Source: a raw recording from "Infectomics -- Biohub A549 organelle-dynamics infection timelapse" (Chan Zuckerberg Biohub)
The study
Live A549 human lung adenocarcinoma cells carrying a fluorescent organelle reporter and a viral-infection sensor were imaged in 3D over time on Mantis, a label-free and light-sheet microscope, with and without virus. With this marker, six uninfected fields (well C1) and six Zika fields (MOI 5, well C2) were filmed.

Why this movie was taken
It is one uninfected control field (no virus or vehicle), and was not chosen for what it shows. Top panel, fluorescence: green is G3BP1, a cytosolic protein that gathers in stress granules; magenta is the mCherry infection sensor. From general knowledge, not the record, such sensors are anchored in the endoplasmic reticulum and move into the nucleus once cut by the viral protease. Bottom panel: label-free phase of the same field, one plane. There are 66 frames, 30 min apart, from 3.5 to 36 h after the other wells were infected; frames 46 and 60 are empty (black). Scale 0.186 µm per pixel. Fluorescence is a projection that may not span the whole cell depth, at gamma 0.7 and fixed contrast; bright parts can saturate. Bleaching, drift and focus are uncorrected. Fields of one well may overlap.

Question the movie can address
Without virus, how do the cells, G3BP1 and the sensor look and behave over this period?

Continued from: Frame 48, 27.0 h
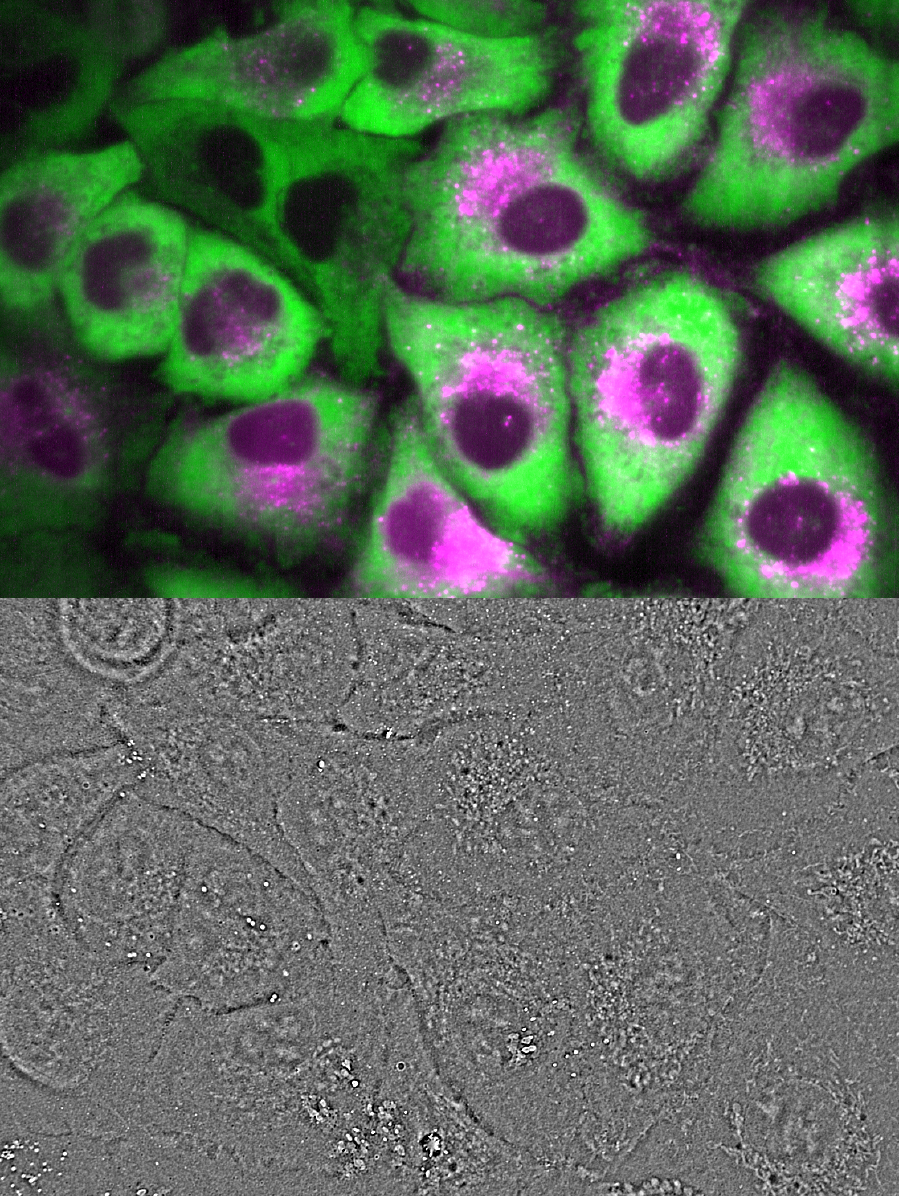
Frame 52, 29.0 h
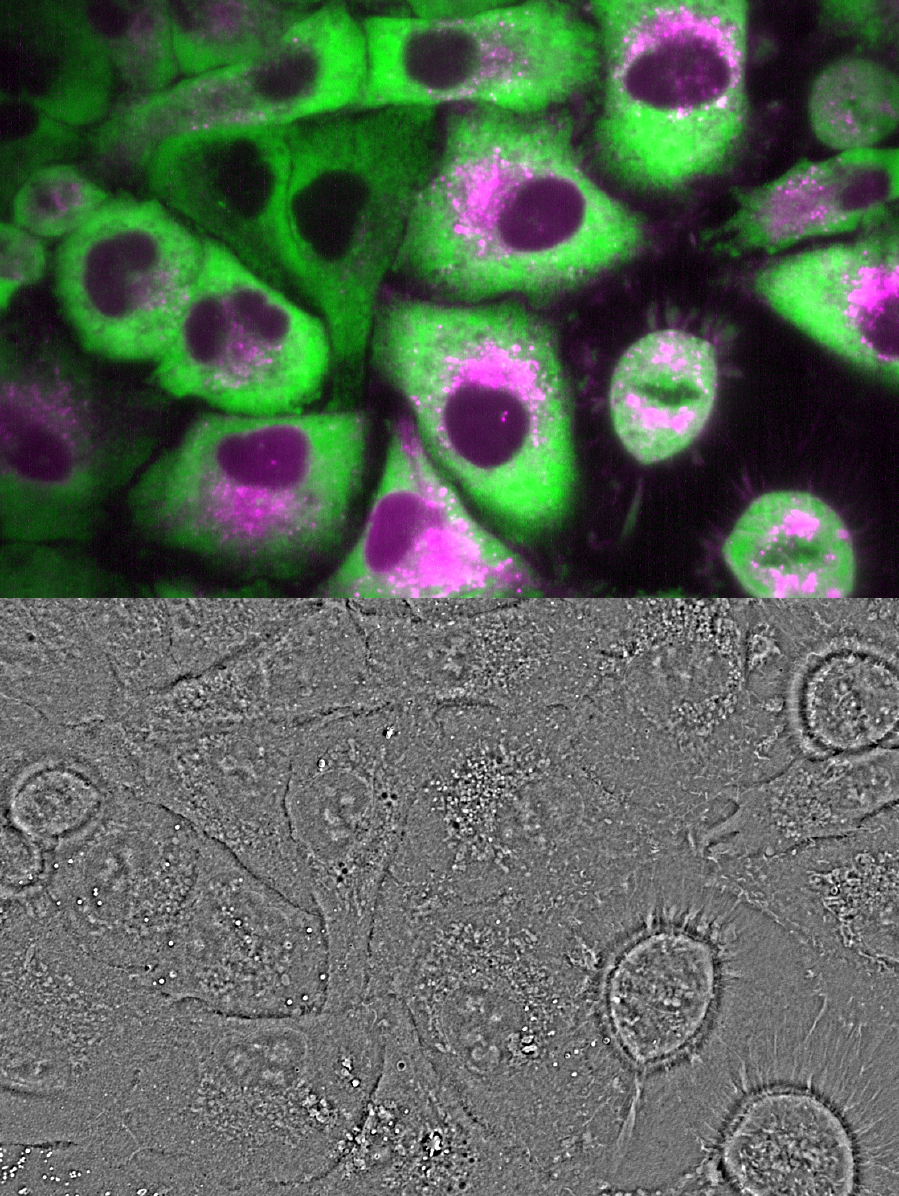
The upper-left sphere was mitotic, and four more cells have entered or passed through mitosis almost together. By 27.5 h the sphere had become two cells with a shared border and re-forming nuclei. The right-centre and lower-right cells were flat with intact nuclei at 28.5 h; by 29.0 h both are rounded on radiating retraction fibres, each with a dark, metaphase-like plate between two mCherry clusters. The upper-right cell has also become a sphere with G3BP1 throughout, probably at an earlier stage. At the left edge, a cell rounded by 28.5 h and is now two compact bodies, probably daughters. Such synchrony could reflect shared ancestry, untraced here, or chance.

In the right-centre cell, the mCherry cluster spread from one nuclear flank over and around the nucleus by 28.0 h, then toward opposite ends by 28.5 h, probably as centrosomes separated. Its division favours premitotic redistribution, not focus alone, as the reason puncta overlay its nucleus at 27.0 h.

Their rounding opens a large gap, while an elongated cell pushes in from the right. The lobed nucleus shows its cleft again, arguing against lobe fusion. No clear stress granules form, and intact nuclei show no obvious sensor gain.

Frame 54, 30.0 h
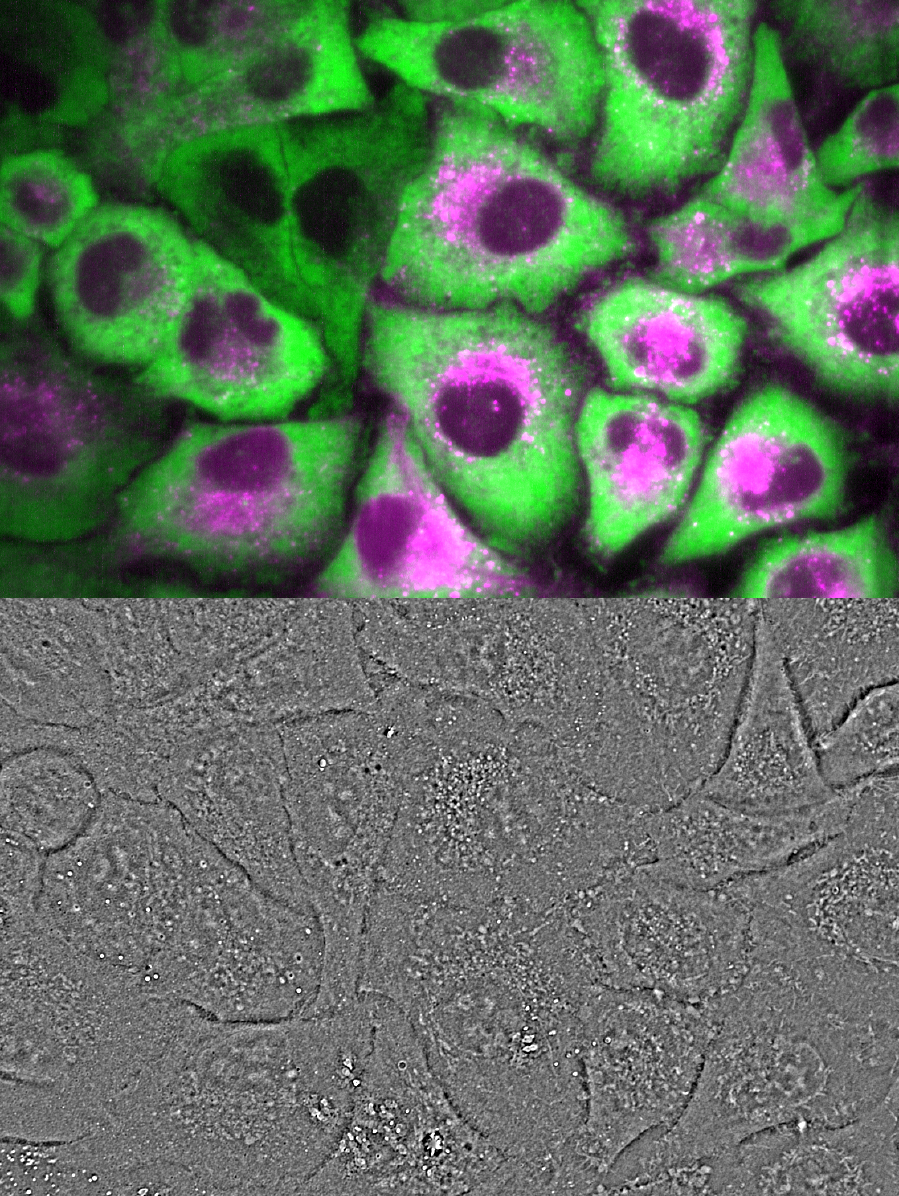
All four mitoses have ended in division, and their daughters are closing the gap. The two cells with metaphase-like plates each became two separate-looking daughters within 30 min, placed on either side of the former plate. At 29.5 h the lower-right pair still had ragged, lobed margins, probably from late cytokinetic blebbing and re-adhesion; by 30.0 h their edges were smooth and the visible nuclei clearer. The upper-right sphere also split, confirming it was mitotic, and one daughter has stretched into a tall triangle. The left-edge pair is flattening, with G3BP1-free nuclei.

In the right-centre daughters, the new nuclei look curved or lobed around a central mCherry mass. Chromosomes probably wrapped around pole-associated organelles as the envelope re-formed, which could also explain the lobed nuclei seen earlier. Organelles lying above or below the nucleus could add to this appearance, so it is not evidence of sensor import.

G3BP1 shows no clear stress granules after this burst of divisions.

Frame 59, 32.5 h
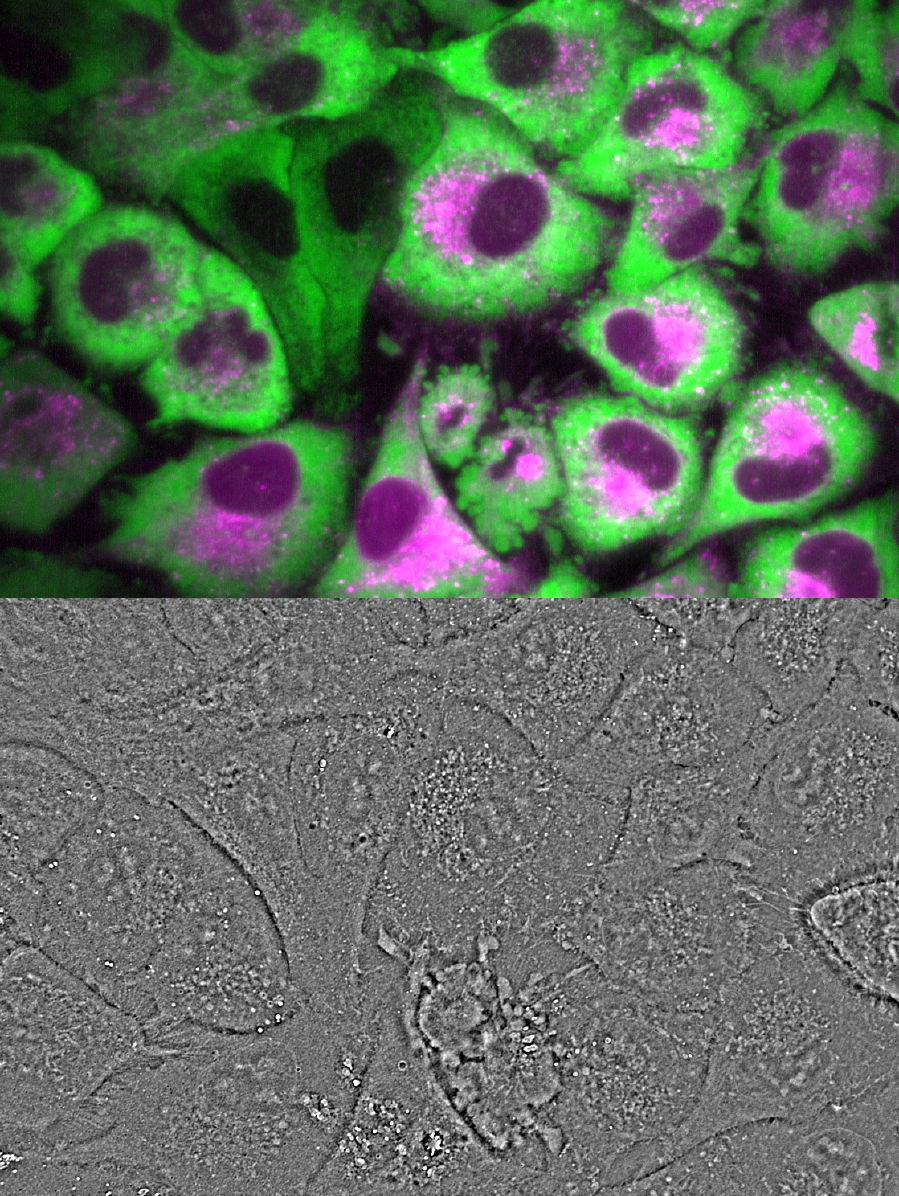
Division continues, and the central cell now shows its most violent phase. Its nucleus was intact at 31.5 h. By 32.0 h G3BP1 surrounded dark, chromosome-like patches between two mCherry clusters, and the margins had pulled in. By 32.5 h there are two unequal, heavily blebbing bodies, each with a small dark centre. Late cytokinesis is likely, as in the first division, but apoptosis or a faulty division is not excluded until they re-spread.

The large upper-right cell rounded by 31.5 h, with mCherry at opposite sides, and has split; the visible daughter has already rebuilt its nucleus. The right-edge cell has rounded, and the dim lower-left cell has contracted and lost its clear nucleus; both are probably entering mitosis.

The right-centre daughters' lobed nuclei became single, kidney-shaped nuclei by 31.5–32.0 h, with mCherry organelles in the hollow. This supports wrapping around pole organelles. The fourth pair's right-hand daughter, whose nucleus bent around such organelles within four hours of division, is still lobed more than 21 h after it, so the folding resolves quickly in some cells and persists in others. In other human cells, microtubules detached from the centrosome at telophase lead to lobed nuclei (PMC4350100). No clear stress granules form.

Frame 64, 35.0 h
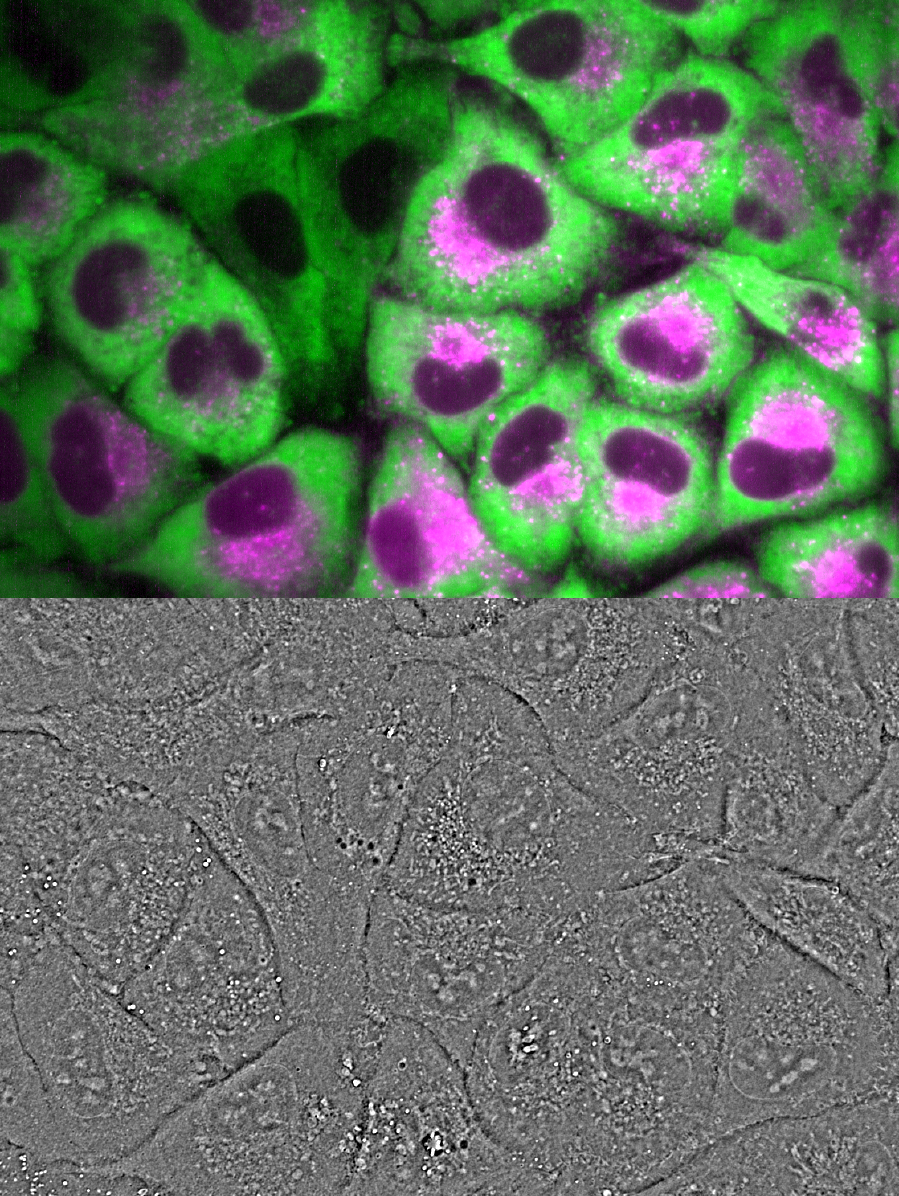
The central cell's blebbing was late cytokinesis, not apoptosis. By 33.5 h both bodies had become smooth-edged, spread daughters with G3BP1-free nuclei, and by 35.0 h the nuclei are larger and the gap has largely closed. Although the blebbing bodies looked unequal, the daughters are similar in size, so much of that asymmetry was probably temporary shape.

Both new nuclei are indented, with mCherry organelles in the hollow. The lower-right cells that divided around 29.5 h still have this shape more than five hours later, and both cells of the fourth pair are still indented or lobed 24 h after division. An indentation can thus persist well into interphase, and multiple lobes resolve in some cells but not all; centrosome-associated organelles may hold the hollow.

The dim lower-left cell has probably divided too, as two adjacent dim cells with clear nuclei now occupy its place. The right-edge cell has re-formed a nucleus and stretched a pointed process toward its neighbours; a sister is not identifiable. Beside that process, a small cell has shifted away by roughly 12 µm.

No clear stress granules form, and the rebuilt nuclei show no obvious diffuse sensor gain.

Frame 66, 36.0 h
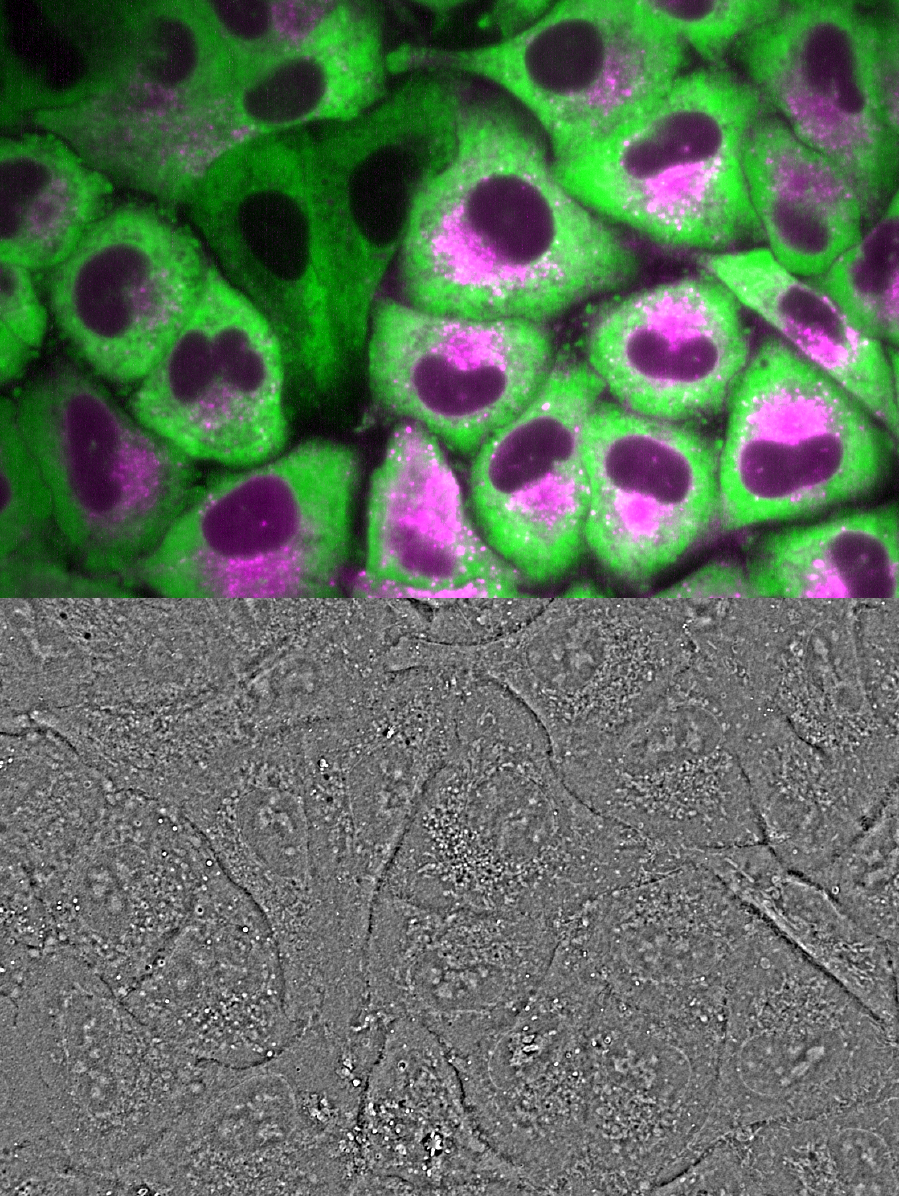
No new division is visible in this last hour. The mCherry-rich cell at the lower edge has pulled in its left flank and narrowed to a column, its nucleus less distinct beneath organelles. This could be early mitotic rounding or simple contraction, and the movie ends before it resolves.

Nuclei and organelles keep rearranging. In the upper right-centre daughter, the nucleus turned from oblique to level while its cluster swung the same way and settled in a deeper hollow, supporting coupling, probably through the centrosome. In the slender right-hand cell, puncta that overlay the nucleus moved toward one end, exposing a clear, elongated nucleus, as expected for cytoplasmic organelles. The lobed nucleus of the fourth pair's right-hand daughter remains cleft 25 h after its division.

Across 32.5 h, this uninfected field kept crawling, dividing and packing closer without clear stress granules or obvious sensor accumulation in nuclei. Saturation could hide small granules, and resting nuclear brightness differs between cells, so infection calls should use each cell's change from its own baseline.

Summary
Uninfected A549 cells crawl, round up, divide and re-spread while G3BP1 stays dispersed in the cytosol. Early on, sparse cells were highly motile: a spindle-shaped cell reversed polarity between 5.0 and 6.0 h, then crawled about a body length by 7.0 h. About fifteen divisions were seen between 4.5 and 33 h, including four nearly together at 29.0-30.0 h, plus several probable ones at the field edge. Each cell seen whole retracted its margins, often onto fine fibres, and G3BP1 entered the former nuclear space, as expected when the envelope opens. Chromosomes lined up in a G3BP1-free plate where this was resolved, and two daughters usually appeared within about an hour of rounding. Blebbing at 4.5, 13.0 and 32.5 h gave way to spread daughters, so it was late cytokinesis rather than death. Rebuilt nuclei excluded G3BP1 again and enlarged. Daughters refilled the gaps, and by 36.0 h the field was much more tightly packed and cells kept more compact shapes.

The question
The movie answers this clearly for cell behaviour, partly for the reporters. Cells remained motile and proliferative, with no clearly identified death (5.0, 8.5, 17.5, 30.0, 35.0 h). G3BP1 levels differed between cells, but no clear stress granules formed, even in mitosis (8.5, 29.0 h). Saturation, projection and overlapping mCherry puncta could hide small granules. The sensor stayed mainly in juxtanuclear clusters and puncta, and intact nuclei kept a weak signal without obvious sustained gain (3.5, 17.5, 27.0, 36.0 h). That signal varied, being brightest in mCherry-rich cells. Small sensor steps at 9.5 h (down) and 18.5 h (up) also affected cell-free gaps and other fields, so they are not cell responses. In one Zika field shown with the same contrast, G3BP1 granules and sensor-filled nuclei are plain, so their absence here is not a display failure. One field, without bleaching correction, still cannot set a quantitative baseline.

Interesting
1. mCherry organelles gathered on both sides of metaphase-like plates (8.5, 16.5, 29.0 h) and reached both daughters. In some cells they lay over the nucleus or at its opposite sides shortly before rounding (3.5, 16.0, 28.5 h). Spindle-pole association may share them out; the pattern is clear, their identity is not. Lysosome, Golgi and ER markers with a centrosome label, plus brief microtubule depolymerisation, would test this.

2. Several nuclei re-formed or bent around mCherry organelles after division and stayed indented. The right-hand daughter of the 11.0 h division had a crescent nucleus by 15.0 h, several lobes by 22.5 h and a cleft still at 36.0 h; the lower-right cells stayed indented for over six hours. Centrosome-linked organelles or microtubules may hold the hollow; I am moderately confident of the association, not the cause. Lamin and centrosome imaging in 3D, with dynein or microtubule inhibition, could separate this from crowding.

3. Mitosis seems able to both erase and start nuclear lobing. A lobed or paired nucleus at 3.5 h gave one metaphase-like plate and apparently single-nucleus daughters by 8.5 h, and another lobed cell did likewise by 17.5 h, yet cells with smooth nuclei gave indented or lobed daughters (15.0, 30.0, 35.0 h). Whether two genomes were pooled is uncertain. A histone label, lineage tracking and DNA-content measurement would distinguish these.

